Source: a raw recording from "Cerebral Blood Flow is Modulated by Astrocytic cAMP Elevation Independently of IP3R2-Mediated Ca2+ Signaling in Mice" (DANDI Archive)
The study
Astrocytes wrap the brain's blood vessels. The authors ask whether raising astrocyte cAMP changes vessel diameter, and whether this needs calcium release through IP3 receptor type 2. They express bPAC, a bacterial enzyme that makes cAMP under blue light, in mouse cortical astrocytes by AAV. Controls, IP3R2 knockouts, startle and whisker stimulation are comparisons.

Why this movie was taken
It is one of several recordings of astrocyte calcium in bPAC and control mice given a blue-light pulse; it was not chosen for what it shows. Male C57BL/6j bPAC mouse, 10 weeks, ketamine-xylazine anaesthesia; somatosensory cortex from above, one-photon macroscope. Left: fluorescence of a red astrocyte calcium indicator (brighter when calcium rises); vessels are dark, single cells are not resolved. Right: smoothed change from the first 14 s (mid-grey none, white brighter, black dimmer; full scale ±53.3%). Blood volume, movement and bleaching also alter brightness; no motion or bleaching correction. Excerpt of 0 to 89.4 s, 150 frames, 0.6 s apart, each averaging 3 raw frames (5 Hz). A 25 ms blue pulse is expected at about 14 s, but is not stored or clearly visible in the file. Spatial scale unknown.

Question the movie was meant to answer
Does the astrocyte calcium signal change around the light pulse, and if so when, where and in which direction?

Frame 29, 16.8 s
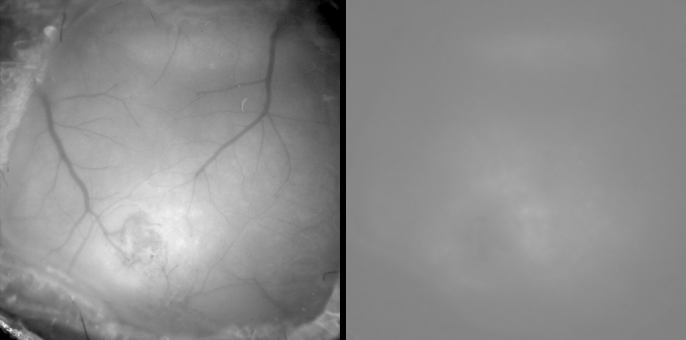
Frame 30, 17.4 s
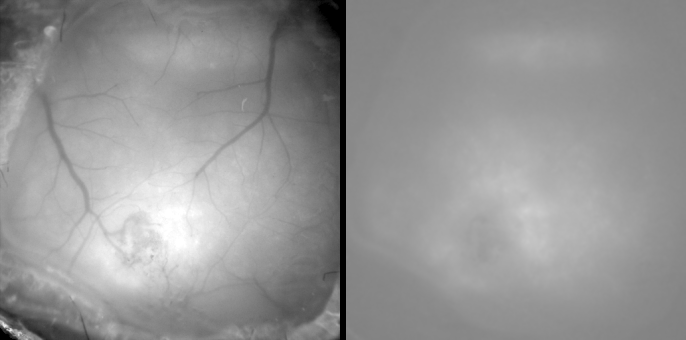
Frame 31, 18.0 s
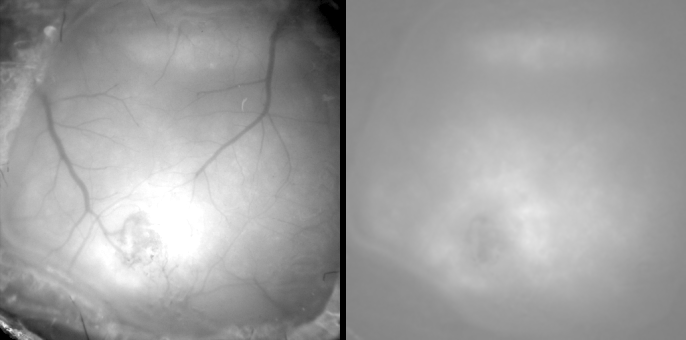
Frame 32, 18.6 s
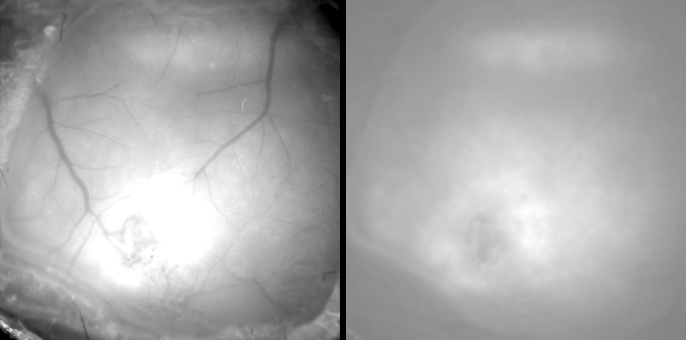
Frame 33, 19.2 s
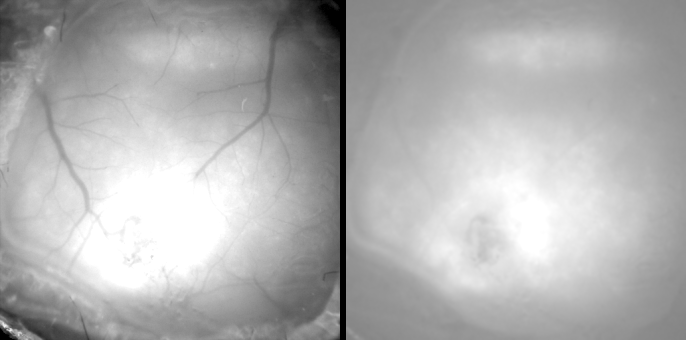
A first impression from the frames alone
A brief light pulse is followed by one delayed, nearly synchronous, large astrocyte calcium rise. The population signal is flat at 15.0 s, lifts slightly at 15.6 s, steepens to 18.0 s and peaks at about 21 s. It grows in place with no advancing edge. The delay and the 5 to 6 s climb are far longer than a 25 ms flash, so this is not direct light pickup. cAMP is not the classical trigger of IP3R2 release, and the animal is anaesthetised, so a response above 50% is notable. Inference: cAMP builds up in many cells in parallel and then sensitises a regenerative release step. An indirect trigger, such as noradrenaline release or a photochemical effect on the red indicator, is not excluded by this movie.

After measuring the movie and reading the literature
Light-made cAMP is followed by astrocyte calcium surge
In all 5 recordings opened from mice whose cortical astrocytes carry a light-driven cAMP enzyme, the astrocyte calcium signal surged once, starting about 1 to 3.5 s after the expected blue flash, and it did not in the 1 control recording.

What could not be tested comes first. The pulse time is not stored, only one control was available and its indicator was not shown to work, and no movie here blocks or measures cAMP, IP3 receptors, ATP or noradrenaline. The source paper could not be read.

What is seen is clear. In astrocytes carrying bPAC, which makes cAMP in blue light, the calcium signal is flat to 14.4 s, lifts by 0.5% at 15.0 s and climbs for about 6 s. The window mean peaks near +41% at 21 s, with a half-width of 7.3 s. The brightest tissue clips in the display; unclipped regions reach 40-44%. The field rises within about 0.6 s without a travelling front, though smoothing and scattered light flatter that synchrony. The image does not move. Averaging and excerpting cannot create a rise this slow, but could hide the flash itself.

The surge is present in 5 of 5 bPAC recordings, with window-mean peaks of 7 to 41%, and in 0 of 1 control: 0.00 +/- 0.09%, where a planted 1% surge is recovered. This favours a bPAC-dependent event over a general startle, and over indicator photoactivation, which in R-GECO1 fades within about a second. Against my reading: the control differs in sex and age, oscillates and drifts, and rec 23 begins to drift upward at about 13.8 s.

The mechanism is untested. A purely all-or-none release fits poorly with one window giving 41% and 7% with nearly the same map, although light dose and order are unknown. The nearest paper opened shows that a light-driven Gs receptor raises calcium in cultured astrocytes through adenylate cyclase, phospholipase C and released ATP. In living cortex a light-driven Gq receptor gives a similarly delayed surge. Other work finds beta-receptor cAMP without calcium, and Gs-DREADD results conflict. What remains beyond the nearest paper is living cortex, a receptor-free cyclase and one brief pulse.

A step below baseline follows, -8.7% here to the end of the clip. I narrow this: the control ends at -4.3% and also declines most in the centre, so only the main movie and rec 14 end clearly lower than the control. Its cause is unknown; large vessels did not widen within the limits of the fit.

The title of the source paper and the deposited recordings make it very likely that the surge is already plotted there. I score a real, repeatable effect of modest interest.

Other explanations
1) Blue photoactivation of the red indicator (~3%). For: occurs in R-GECO1. Against: it fades with a half-life of 0.56-0.94 s and RCaMP lacks it (PMC3586699); here there is a delay and a climb of several seconds, and the control is flat. Indicator identity is unknown.
2) Light startle / noradrenaline (~5%). For: noradrenaline raises astrocyte calcium (PMC6981284). Against: absent in 1 of 1 control; xylazine should quiet noradrenaline release (established knowledge). A noradrenergic step downstream of bPAC is open.
3) Blood volume or movement causing the rise (~2%). Against: size, no shift, large-vessel width steady. For: small arterioles not measured, and a fixed-threshold dark-vessel area swelled by 11-36% during the rise in the 5 bPAC movies, which I read as brighter parenchyma raising contrast.
4) The control lacks a working indicator, so the group difference is uninformative (~10%). Control centre brightness, 8436 raw, lies within the bPAC range 5074-11685, but that does not prove expression.
5) The indicator responds to pH or cAMP rather than calcium (~5%). The record calls it a calcium indicator; a fall back through baseline within about 20 s is unlike long cAMP signals after bPAC (established knowledge). No calcium-blind control.
6) Spontaneous surges unrelated to the pulse (~1%). Against: all 5 start within 15-17.5 s. For: pulse time is not stored.

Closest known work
NEAREST: PMC4169180 (opened at passages). Cultured astrocytes with light-driven Gs-coupled optoB2AR show calcium rises abolished by an adenylate cyclase blocker and by a PLC blocker, mostly through ATP/P2Y1. Same: light -> adenylate cyclase -> astrocyte calcium. Left as new relative to it: living cortex, a receptor-free cyclase, one 25 ms pulse. That remainder is very probably the source paper's own.
PMC8019746 (opened): Gq receptor optoA1AR in cortical astrocytes in vivo; after a 1 s blue pulse, onset 2.8-5.7 s and rise 4.9 s. Same: delayed surge. Differs: Gq pathway, two-photon imaging, decay 22-37 s.
PMC10083367 (review, opened): Gs-DREADD raises hippocampal astrocyte calcium in some studies and not others; authors suspect Gq promiscuity, which bPAC would bypass.
PMC12554215 (opened): DdPAC in cortical astrocytes, IP3R2-independent potentiation and hemodynamic increases; no light-evoked calcium trace in the passages read.
PMC13355343 (opened): cites earlier work with noradrenaline calcium via alpha1 and alpha2, not beta, receptors; against a simple cAMP -> calcium rule.
PMC6981284 (opened): cortical noradrenaline calcium needs alpha1, not beta; cAMP follows beta.
PMC12260423: source paper, tried, not readable.
PMC12440239 (opened), PMC11209656 (opened), PMC10487464 (opened): ChR2-driven astrocyte calcium; cortical Gs and memory; no relevant passage returned for the last two.

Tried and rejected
Direct flash pickup: no one-frame step, weak because a 25 ms flash is diluted by averaging. Motion: <=0.08 px, validated by a planted shift; an earlier estimate returned exact zeros and was not trusted. A check failed on a software argument and was replaced by a check. Fixed-threshold vessel area swelled but fitted widths did not: taken as a contrast effect. Travelling wave: timing spread 0.6-1.1 s; stronger zones earlier in 4 of 5 movies, not rec 23. Bleaching as sole cause of the later step: late slope near zero in 3 of 5 bPAC movies or slightly positive/negative (-0.017 to +0.005 %/s) against -0.048 %/s in the control, so unlikely in main and rec 14; but pre-pulse slope in main is -0.11 %/s, so a contribution is not excluded, and the steps in rec 20 and 28 (-1.9, -2.0%) are no larger than ordinary drift. Tenth search refused, search budget used.

